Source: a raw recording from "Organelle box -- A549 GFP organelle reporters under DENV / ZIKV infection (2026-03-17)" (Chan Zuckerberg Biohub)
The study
Live A549 human lung adenocarcinoma cells, each well carrying one GFP-tagged organelle marker, were imaged in 3D every 6 hours on a spinning-disk confocal, either uninfected (two replicate wells) or infected with Dengue or Zika virus. The collection lets organelle reporters be compared between conditions over time.

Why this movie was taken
It is one field of an uninfected control well (A4), one of 17 uninfected fields with this marker; 9 Dengue fields are listed for comparison. Left: GFP-tagged SLC3A2, a plasma membrane marker, as a maximum projection that may not span the cells' whole depth, reduced in size and shown with gamma 0.7; the brightest parts can saturate. Right: label-free phase, one plane. No channel reports infection. There are only 5 frames, at 0, 6, 12, 18 and 24 h after the first, so cells can move, divide or detach unseen between frames. Scale 0.353 µm per pixel; contrast is fixed, with no added correction for bleaching, drift or focus. Fields of one well may overlap and are not independent replicates. The field was not chosen for what it shows and may be uneventful.

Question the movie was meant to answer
Without virus, what do the cells and their SLC3A2 signal look like over 24 h, and what, if anything, changes, as a baseline for the infected wells?

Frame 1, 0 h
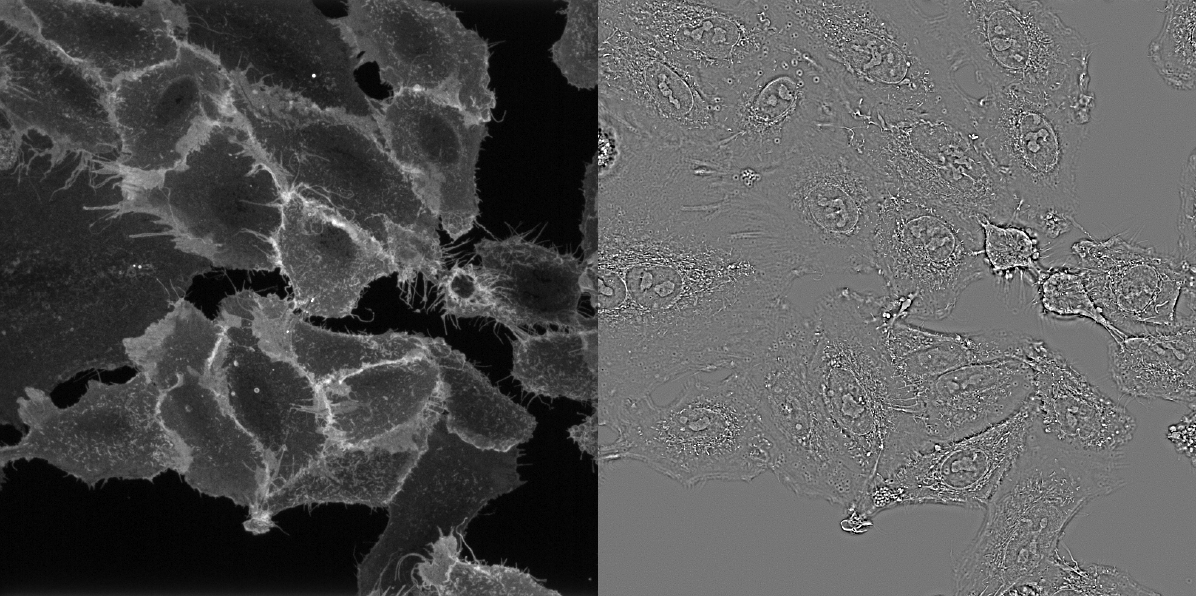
These are A549 lung epithelial cells growing as a loose, incomplete sheet, and the GFP tag reports SLC3A2 (CD98 heavy chain). From other work, this single-pass glycoprotein carries amino acid transporters such as LAT1 and xCT to the cell surface and binds β1 integrins, linking nutrient uptake to adhesion. Flaviviruses remodel internal membranes and burden the secretory pathway, so surface delivery of SLC3A2 could be altered; this well shows what happens without virus.

The cells now look well spread and attached, with most SLC3A2 at the surface. It outlines contacts between neighbours, where two membranes stand side by side, and brightens where thin lamellae probably overlap, so those bright bands need not mean local enrichment. Short surface streaks are probably microvilli, while fine filopodia or retraction fibres project from free edges and across neighbours. A few small rings and spots inside outlines may be endocytic vesicles. Dark zones over nuclei may partly reflect the limited projection depth.

Expression differs between cells: a very large, flat cell with at least two apparent nuclei is dim. Phase shows intact nuclei with nucleoli in most cells, while two compact cells beside the gap may be recent daughters or poorly attached cells.

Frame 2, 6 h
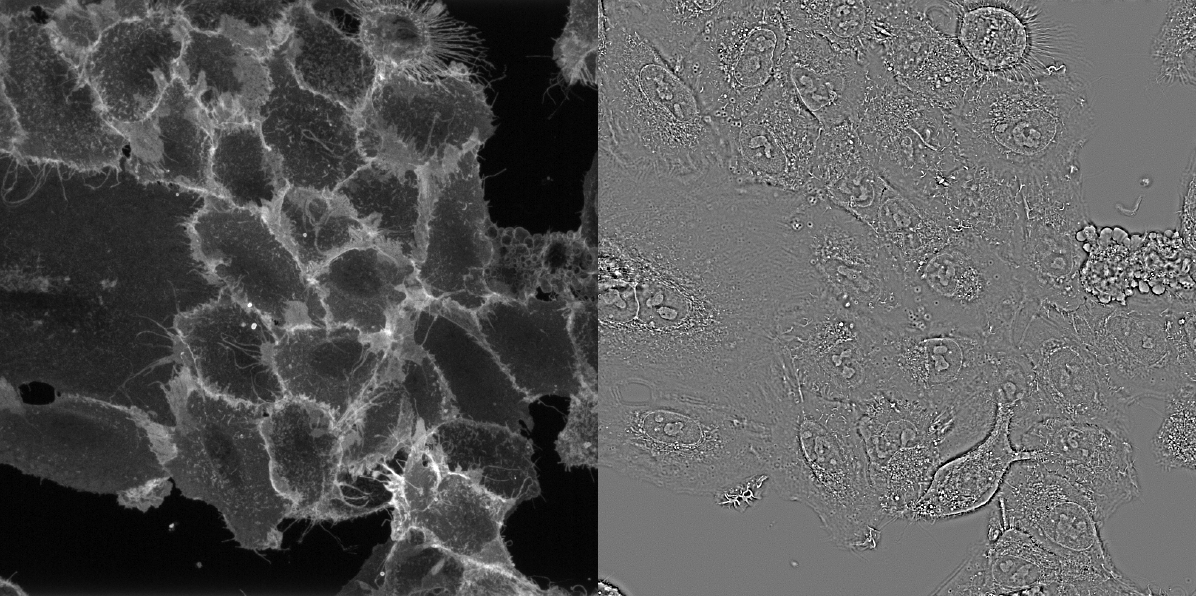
The sheet has closed its central gap and packed more cells into the same area. Smaller, more polygonal cells now meet along SLC3A2-lined borders where there was open space, probably through both migration and unseen divisions; six hours is too long to trace each cell. Lamellae still lap over neighbours, and long, curved SLC3A2-positive fibres lie across cell surfaces, probably retraction fibres left by moving cells.

At the upper edge, one cell has rounded up while staying tethered by a halo of straight fibres, which fits mitotic rounding, although chromosomes are not resolved and cells losing adhesion also round up on such fibres (PMC10165398).

Beside the former compact cells, where a spread cell with an intact nucleus lay at 0 h, a mass of clustered blebs about 40 µm long now carries dim, ring-like SLC3A2, most likely apoptosis. Its two dark centres suggest that more than one cell may be dying; that spread cell or a compact one could be among them. Blebbing therefore occurs here without virus, so a single dying cell in an infected well would not be evidence of infection.

The giant multinucleate cell holds its place and remains dim, at roughly half the typical signal. Granular material with brighter, speckled SLC3A2 now lies beside its nuclei.

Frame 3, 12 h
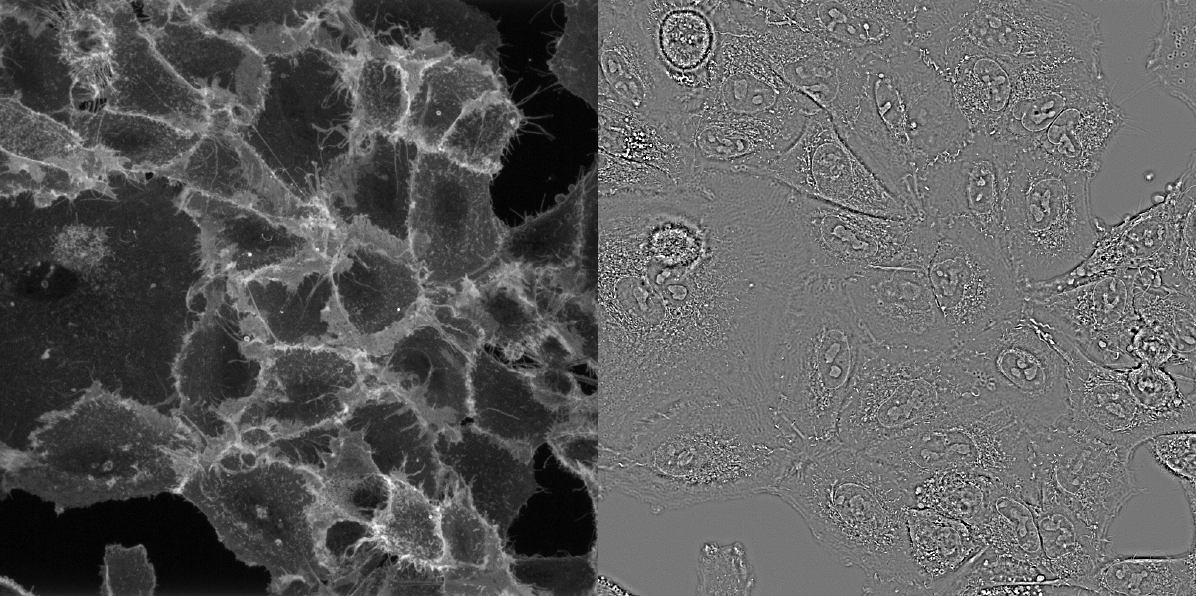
The sheet keeps packing and rearranging without losing its surface SLC3A2. Cells have spread into the small gap at the lower margin, and lamellae there now meet or overlap. At the upper free edge, four intact nuclei lie where one rounded and one flat cell stood at 6 h. This fits at least one division, but the closest pair of nuclei, pressed together, sits over the flat cell's former place, so the rounded cell's own daughters cannot be picked out. The dimmest of these cells probably moved in from outside. Another cell has rounded up farther along the sheet, probably also to divide.

The blebbed cluster is no longer recognisable and spread cells occupy its area; the corpse could have detached, broken up or been cleared by neighbours. Small rounded bodies nearby may be remnants. Next to its site, two compact cells 12 to 16 µm across are joined at a narrow neck: perhaps daughters late in division, or poorly attached cells.

The giant cell remains dim and multinucleate, but a round, phase-dense body about 18 µm across, with bright speckled SLC3A2, now lies beside or over its nuclei. It may be the granular material seen there at 6 h. It could be a loosely attached cell or apoptotic body on top, or engulfed material; a single phase plane and a projection cannot separate these.

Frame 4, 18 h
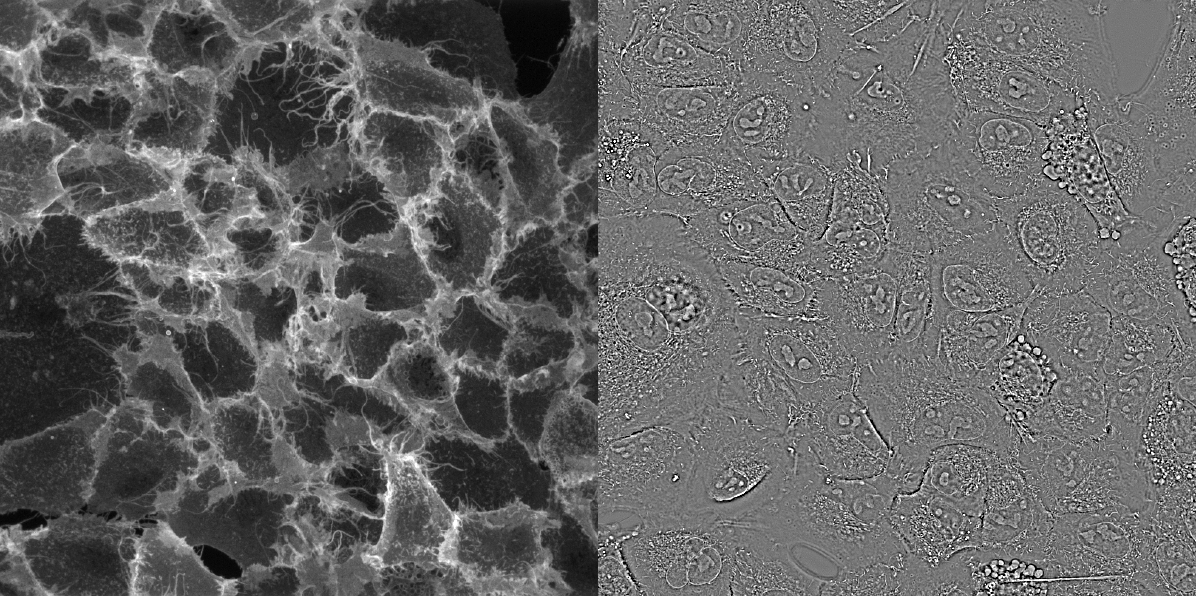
The A549 sheet is approaching confluence: cells now cover about 98% of the field, against 89% at 12 h, leaving small holes at its lower margin and a narrowed upper gap. More small cells crowd the interior, probably through unseen divisions plus inward movement. Where the second rounded cell stood, flat cells with intact nuclei now sit, consistent with division and respreading, though it could also have left.

SLC3A2 remains at the surface, and the signal over covered area rises by nearly a fifth in this interval. The giant cell's own signal does not rise, so brighter illumination is unlikely; more overlapping membrane, more reporter, or both could explain it. Long, wavy fibres have become more prominent over a dim cell, probably as retraction fibres or filopodia from brighter neighbours moving across it.

Phase-dense vesicle clusters, fewer at earlier times, now mark several cells or corpses. In at least one, SLC3A2 forms a honeycomb around dark round holes that fits blebs or large vacuoles; elsewhere lipid or dying material remains possible. Such clusters are not specific to infection.

Neighbours have encroached on the giant cell. Its phase-dense body persists, but its speckled SLC3A2 has faded to a weaker web joined to fibres from a neighbour. That fits degradation, or a neighbour reaching over or taking hold of the body.

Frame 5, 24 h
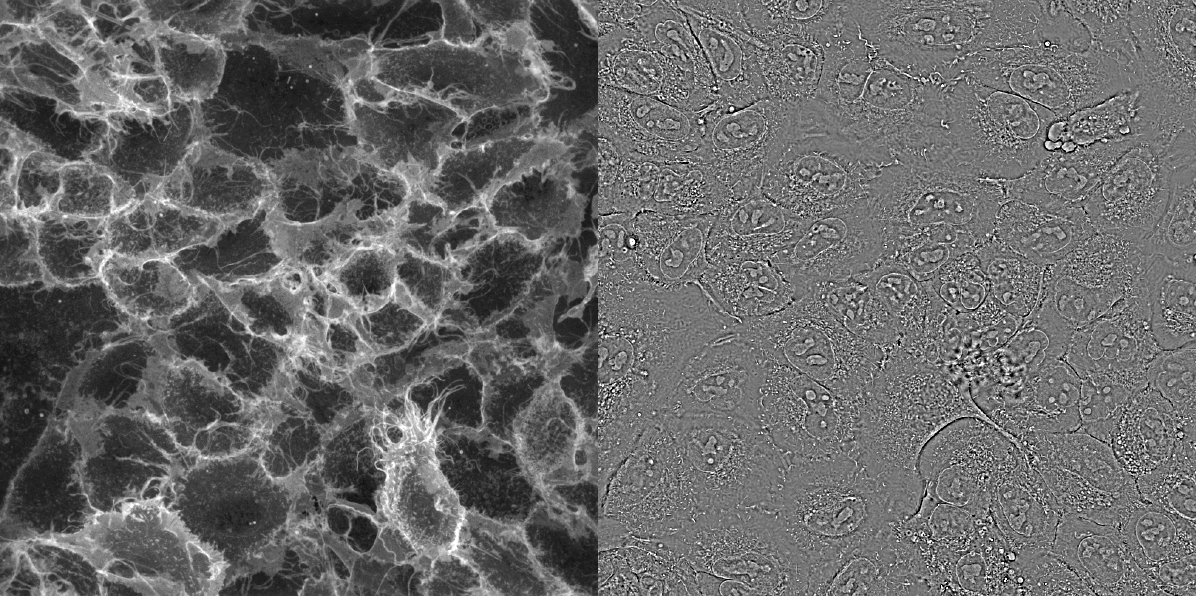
The A549 sheet has become effectively confluent, and cells now rearrange mainly against and over one another. The last clear openings at the upper and lower margins are closed; phase shows roughly sixty nuclei, against about two dozen at 0 h, mostly intact, with no obvious rounded mitotic cell. Division and inward movement probably both contributed.

SLC3A2 still marks borders, overlapping lamellae and fine protrusions, with no evident shift to an internal pool, and its signal over covered area is now about 1.5 times that at 0 h. One bright cell has narrowed, and the fibres it already carried at one end have become a dense tuft, probably retraction fibres from a cell pulling in or climbing over neighbours. A ring enclosing bright spots in the interior could be a membrane cup or engulfed debris.

Most phase-dense vesicle clusters have gone. One dense cluster remains in the interior, and another has shrunk to a compact body with honeycomb SLC3A2, favouring dying material that is being detached or cleared, though focus could contribute. The giant cell's territory in view has shrunk further. Only one of its nuclei is visible, cut by the edge of the field, and the phase-dense body is gone from view, so the body may have been lost, cleared or carried out of sight.

Without virus, then, the baseline is crowding, occasional death and persistent, heterogeneous surface SLC3A2 that brightens with density; infected wells should be compared at similar density.

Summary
These A549 cells keep SLC3A2 at the plasma membrane while they fill open space. From other work, SLC3A2 carries amino acid transporters to the surface and binds β1 integrins (PMC10562705), so it links nutrient uptake to adhesion. At 0 h the cells form a loose sheet covering about 75% of the field, and SLC3A2 outlines contacts, overlapping lamellae and fine protrusions. By 6 h the central gap has closed and smaller cells are packed together. One cell is rounded on straight fibres, probably in mitosis, and a mass of one or more cells is blebbing, probably dying. At 12 h four nuclei lie where the rounded cell and a flat neighbour stood, a second cell has rounded elsewhere, and two compact cells are joined at a neck; no division was seen in progress with certainty. The sheet nears confluence at 18 h and is effectively confluent at 24 h, with roughly sixty nuclei against about two dozen at 0 h. Migration, spreading and probably proliferation all contribute. A giant, dim multinucleate cell loses territory as neighbours crowd in. Vesicle-laden cells or corpses are present from 0 h and most numerous at 18 h; at 24 h one dense cluster and one compact body remain recognisable.

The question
Partly answered. Without virus, the cells stay mostly intact and become crowded (0 versus 24 h), with occasional probable mitosis (6, 12 h) and death-like blebbing (6 h). SLC3A2 remains mainly at the surface in all five frames, varies between cells and shows no evident shift to an internal pool. Its signal over covered area rises about 1.5-fold from 0 to 24 h. Three other uninfected fields, across both wells, rise by about a quarter. The giant cell's signal stays nearly flat, which argues against an illumination change. Crowding and overlap could cause the rise without more SLC3A2 per cell. Expression, turnover and division rate cannot be judged from one projected field every 6 h. Infected wells need comparison at matched density, across replicate wells; a brightening signal or a vesicle-laden cell is not by itself a sign of virus.

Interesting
1. The giant multinucleate cell has granular material with speckled SLC3A2 beside its nuclei at 6 h and a dense, brightly speckled body there at 12 h. At 18 h the body's SLC3A2 is weaker and joined to a neighbour's fibres; by 24 h it is out of view, with the cell partly outside the field. The cell may have engulfed and digested a neighbour or corpse, as airway epithelial cells can do with apoptotic cells (PMC7448217). Loose attachment, or removal by the neighbour, is equally possible. Low confidence. Faster z-stacks with a lysosomal marker would decide.

2. SLC3A2-positive fibres become conspicuous over dim cells at 18 and 24 h. They may be retraction fibres or filopodia from neighbours climbing past. The increase is fairly clear, its cause uncertain. Imaging every few minutes, with mixed membrane colours and actin and integrin labels, would show their origin.

3. Signal is persistently low in the giant cell, about half the typical level at 0 h and less in proportion as its neighbours brighten. Reporter dilution over a large surface, weak transgene expression or lower SLC3A2 are possible. The dimness is clear, the cause unknown. Surface antibody staining for total SLC3A2, compared with GFP, cell area and DNA content, would separate them.

